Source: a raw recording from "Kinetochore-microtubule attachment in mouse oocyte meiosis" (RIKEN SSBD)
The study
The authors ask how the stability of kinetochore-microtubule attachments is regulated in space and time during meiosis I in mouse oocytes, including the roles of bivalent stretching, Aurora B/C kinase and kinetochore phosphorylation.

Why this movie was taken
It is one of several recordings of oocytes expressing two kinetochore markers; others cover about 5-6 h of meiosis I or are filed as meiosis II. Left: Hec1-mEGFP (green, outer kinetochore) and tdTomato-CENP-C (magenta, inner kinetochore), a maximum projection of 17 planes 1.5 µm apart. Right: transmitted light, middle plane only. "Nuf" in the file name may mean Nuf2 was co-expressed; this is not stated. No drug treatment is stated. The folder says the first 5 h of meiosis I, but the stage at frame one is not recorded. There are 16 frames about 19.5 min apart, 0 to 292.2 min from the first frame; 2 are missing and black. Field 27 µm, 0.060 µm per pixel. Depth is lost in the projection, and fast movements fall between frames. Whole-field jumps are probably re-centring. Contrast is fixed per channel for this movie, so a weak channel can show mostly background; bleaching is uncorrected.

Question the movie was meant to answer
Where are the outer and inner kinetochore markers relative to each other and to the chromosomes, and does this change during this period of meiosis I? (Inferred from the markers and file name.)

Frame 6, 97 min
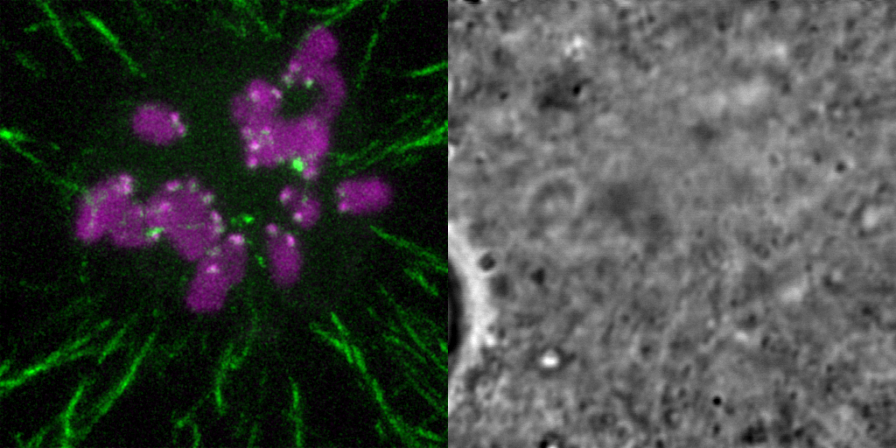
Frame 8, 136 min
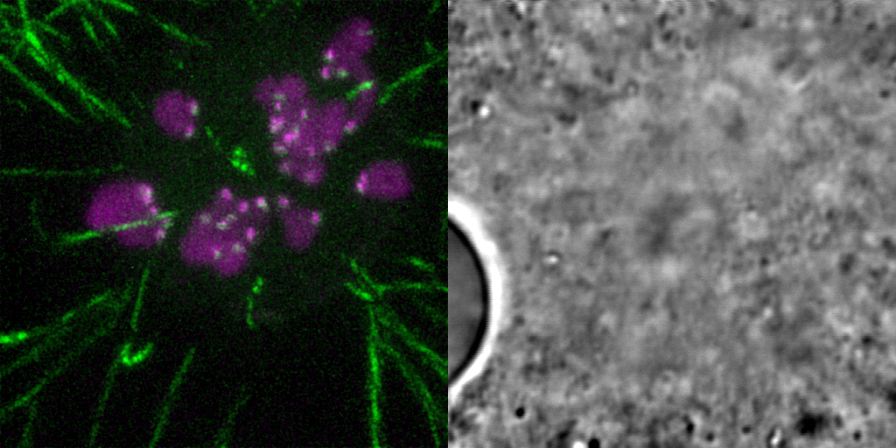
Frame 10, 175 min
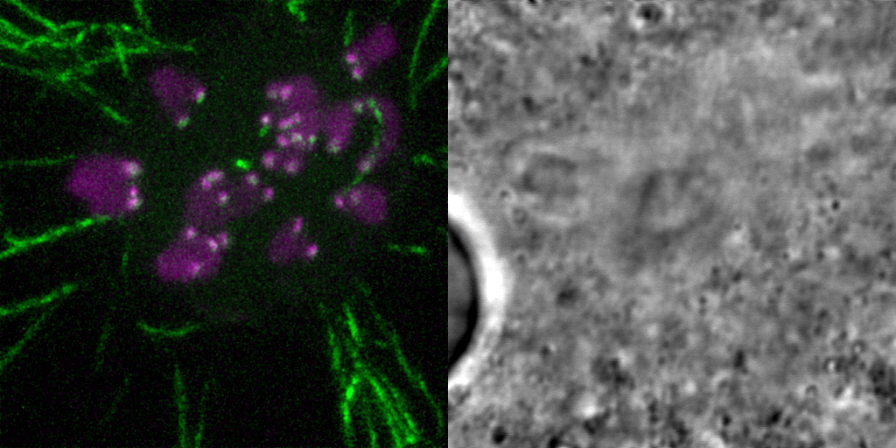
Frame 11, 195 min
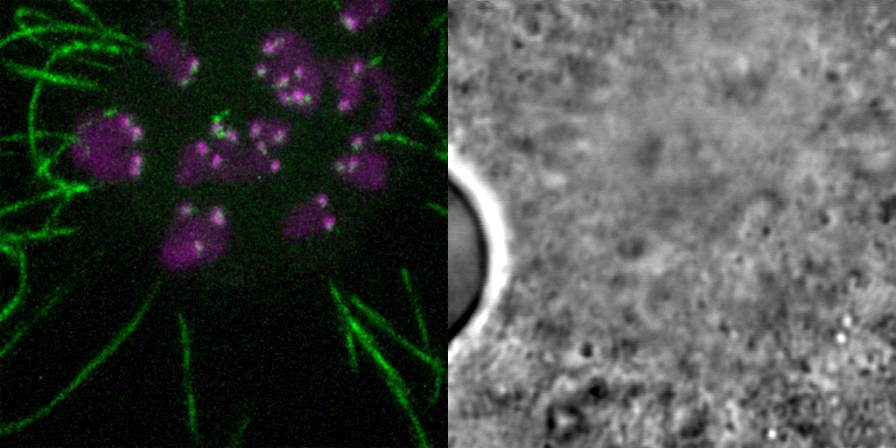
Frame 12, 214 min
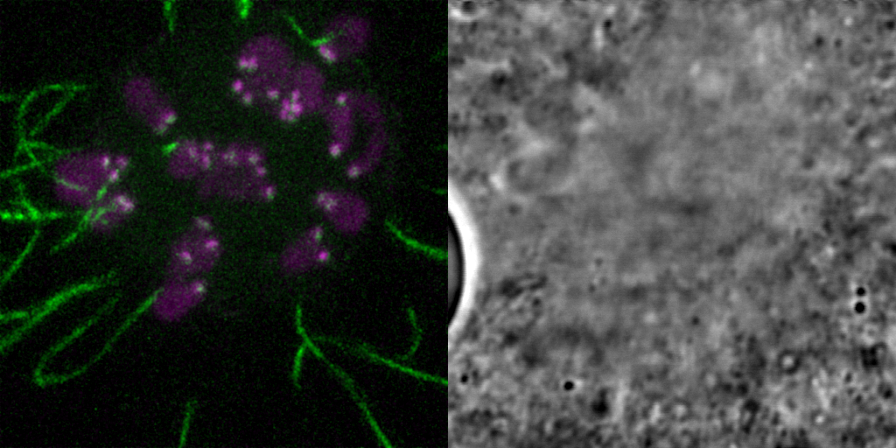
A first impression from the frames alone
Hec1 coats cytoplasmic microtubule-like filaments but hardly labels fibres where the spindle should form. Frames: from 97 min bright Hec1 filaments fill the cytoplasm and mostly stop short of the bivalents. Among the bivalents there is only diffuse Hec1 plus kinetochore dots. Knowledge: Ndc80 binds microtubules directly, its affinity falls when the Hec1 tail is phosphorylated by Aurora kinases, and a dense spindle normally forms around the bivalents. Inference: a chromosome-centred zone may suppress Hec1 binding to the lattice, making expressed Hec1 an accidental reporter of an Aurora-type gradient. Alternatives are few spindle microtubules at this stage, fast turnover that leaves no time for coating, or competition from other microtubule-binding proteins.

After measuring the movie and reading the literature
Kinetochore protein coats cytoplasmic filaments, not spindle fibres
In four of four early mouse oocytes carrying fluorescent Hec1, a kinetochore protein, Hec1 outlined long filaments around the chromosomes far more than among them, and in one oocyte it did so while uncoated spindle fibres were visible; why is untested.

The limits come first. There is no microtubule marker, inhibitor or Hec1 mutant in this dataset, so cause cannot be tested. In the movie itself, transmitted light never shows spindle fibres (11 frames), so from that movie alone one cannot say that Hec1 avoids them. Other oocytes must carry that part.

What is seen is robust. Hec1 normally marks kinetochores; here it also outlines long filaments. With kinetochore dots removed, filaments are sparser among the chromosomes than around them in 26 of 26 frames from four of four early oocytes, roughly three- to seven-fold. A stricter random-shift test reaches a null fraction of 0.05 or less in only 11 of 26 frames. Synthetic filaments of typical brightness are recovered equally well inside and outside, though thin coating would be missed. A maximum projection over about 26 um cannot erase bright filaments; it can place filaments from other depths over the chromosomes, which would weaken the pattern. It also inflates the haze.

Are there spindle fibres to coat? In L5 at 273 min, yes: transmitted light shows aligned fibres (coherence 0.44 against 0.05 outside), green has no matching texture, and coated filaments surround them at that moment. That is one frame of one oocyte. L19 and L8 also show aligned texture without green fibres, but when coated filaments are few. Faint labelling below the control's sensitivity is not excluded.

Several results oppose a chromosome-centred kinase zone as the main cause. Coating does not fade along filaments nearing chromosomes more than elsewhere (n=70 and 67, p=0.86). Some filaments cross the zone. In three of four early oocytes they vanish from the whole field over hours. In L8 and MII the few rods show no clear deficit in the spindle: lower inside in 16 of 32 and 8 of 19 frames. Diffuse Hec1 is raised in the spindle zone, but so is red.

The simplest account is inheritance. The coated network is present at frame 1 in four of four oocytes. Expressed Hec1 may stabilise it, as tagged Hec1 did with microtubules in HeLa cells (PMC3030568); it lingers outside the new spindle, whose rapidly renewed microtubules carry little Hec1 each. Everything after 'present at frame 1' is inference, including that the filaments are microtubules.

The abstract does not mention this; the full paper and Figure S2 could not be read. The nearest opened paper, PMC5626551, describes the reverse selectivity for Ncd in fly oocytes. What may be new is a description, possibly an over-expression effect; a Hec1/tubulin ratio with tail mutants and an Aurora inhibitor would decide.

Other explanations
1. Chromosome-centred Aurora-type zone that strips Hec1 (first reader): about 15% as main cause. For: spatial deficit 26 of 26 early frames; Aurora A and B phosphorylate the tail and lower affinity (review). Against: no extra taper (n=70 vs 67, p=0.86; an earlier taper in L5, 0.84, p=0.0009, a check, vanished when edge filaments were excluded); bright filaments over the zone in projection (18, 20, 9 and 35 objects in four oocytes); loss far from chromosomes too; no clear deficit in L8 or MII. A sharp boundary would escape the taper test.
2. Cell-wide time-dependent change (Cdk1/Aurora activity, or dissolving cytoplasmic microtubules): about 15% as main cause. For: loss throughout the field in 3 of 4. Against: L5 keeps filaments to 273 min, and it gives no spatial difference by itself.
3. Too few microtubules among chromosomes: for main and L11 cannot be told, and quite possible in the first 2 h (about 40% there). Contradicted in L5 frame 15, L19 late and L8.
4. Filaments are Hec1/Nuf2 polymers or another fibre, not microtubules: about 10%. Short thick rods in L8 and MII fit; branching, looping networks before breakdown do not favour it.
5. Display or projection: under 3% for the deficit, more for the haze; red is also raised in the spindle (22.9 vs 14.2), so haze is not proof of binding. Steric exclusion of old filaments by the spindle or nuclear space is part of the best explanation and was not separated.
Probabilities are judgements and overlap.

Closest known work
Nearest opened: PMC5626551 (passages). Drosophila oocytes: 14-3-3 keeps kinesin-14 Ncd off non-spindle microtubules and Aurora B releases it near chromosomes. Same: a protein tells spindle from non-spindle microtubules in an oocyte. Differs: opposite direction, other protein and species, tested with mutants. Left as new: Hec1 on cytoplasmic filaments but not on visible spindle fibres in mouse oocytes, as a description only.
PMC7054225 (opened, passages): review; tail phosphorylation by Aurora A/B lowers NDC80 affinity. Same proposed mechanism; not about free Hec1 on cytoplasmic filaments in the passages read.
PMC3030568 (opened, passages): EGFP-Hec1 in HeLa gives bundles and nocodazole-resistant microtubules. Same: tagged Hec1 can stabilise microtubules. Differs: N-terminal tag, mitosis, mainly at kinetochores.
PMC7253481 (opened, passages) and PMC12214816 (opened, passages): NDC80 in mouse oocytes; no coated cytoplasmic filaments in the passages read.
PMC3659288 (opened, passages): Hec1 in oocyte G2-M; none found.

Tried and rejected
'Rods mostly lie outside the spindle' in L8 and MII: withdrawn after counting (16 of 32 and 8 of 19 frames).
Spindle fibres shown in every oocyte: rejected; main and L11 show none in transmitted light.
Taper towards chromosomes: seen in L5, not specific.
Haze hiding filaments: rejected for contrast of 40 and above, not for thin coating.
Hec1 moving from filaments to spindle: mean green falls in main and L11, flat in L19 and L5; not interpretable with re-centring and bleaching.
First script failed. The last two searches were refused, so cytoplasmic microtubules at nuclear breakdown and spindle-domain enrichment were not searched.

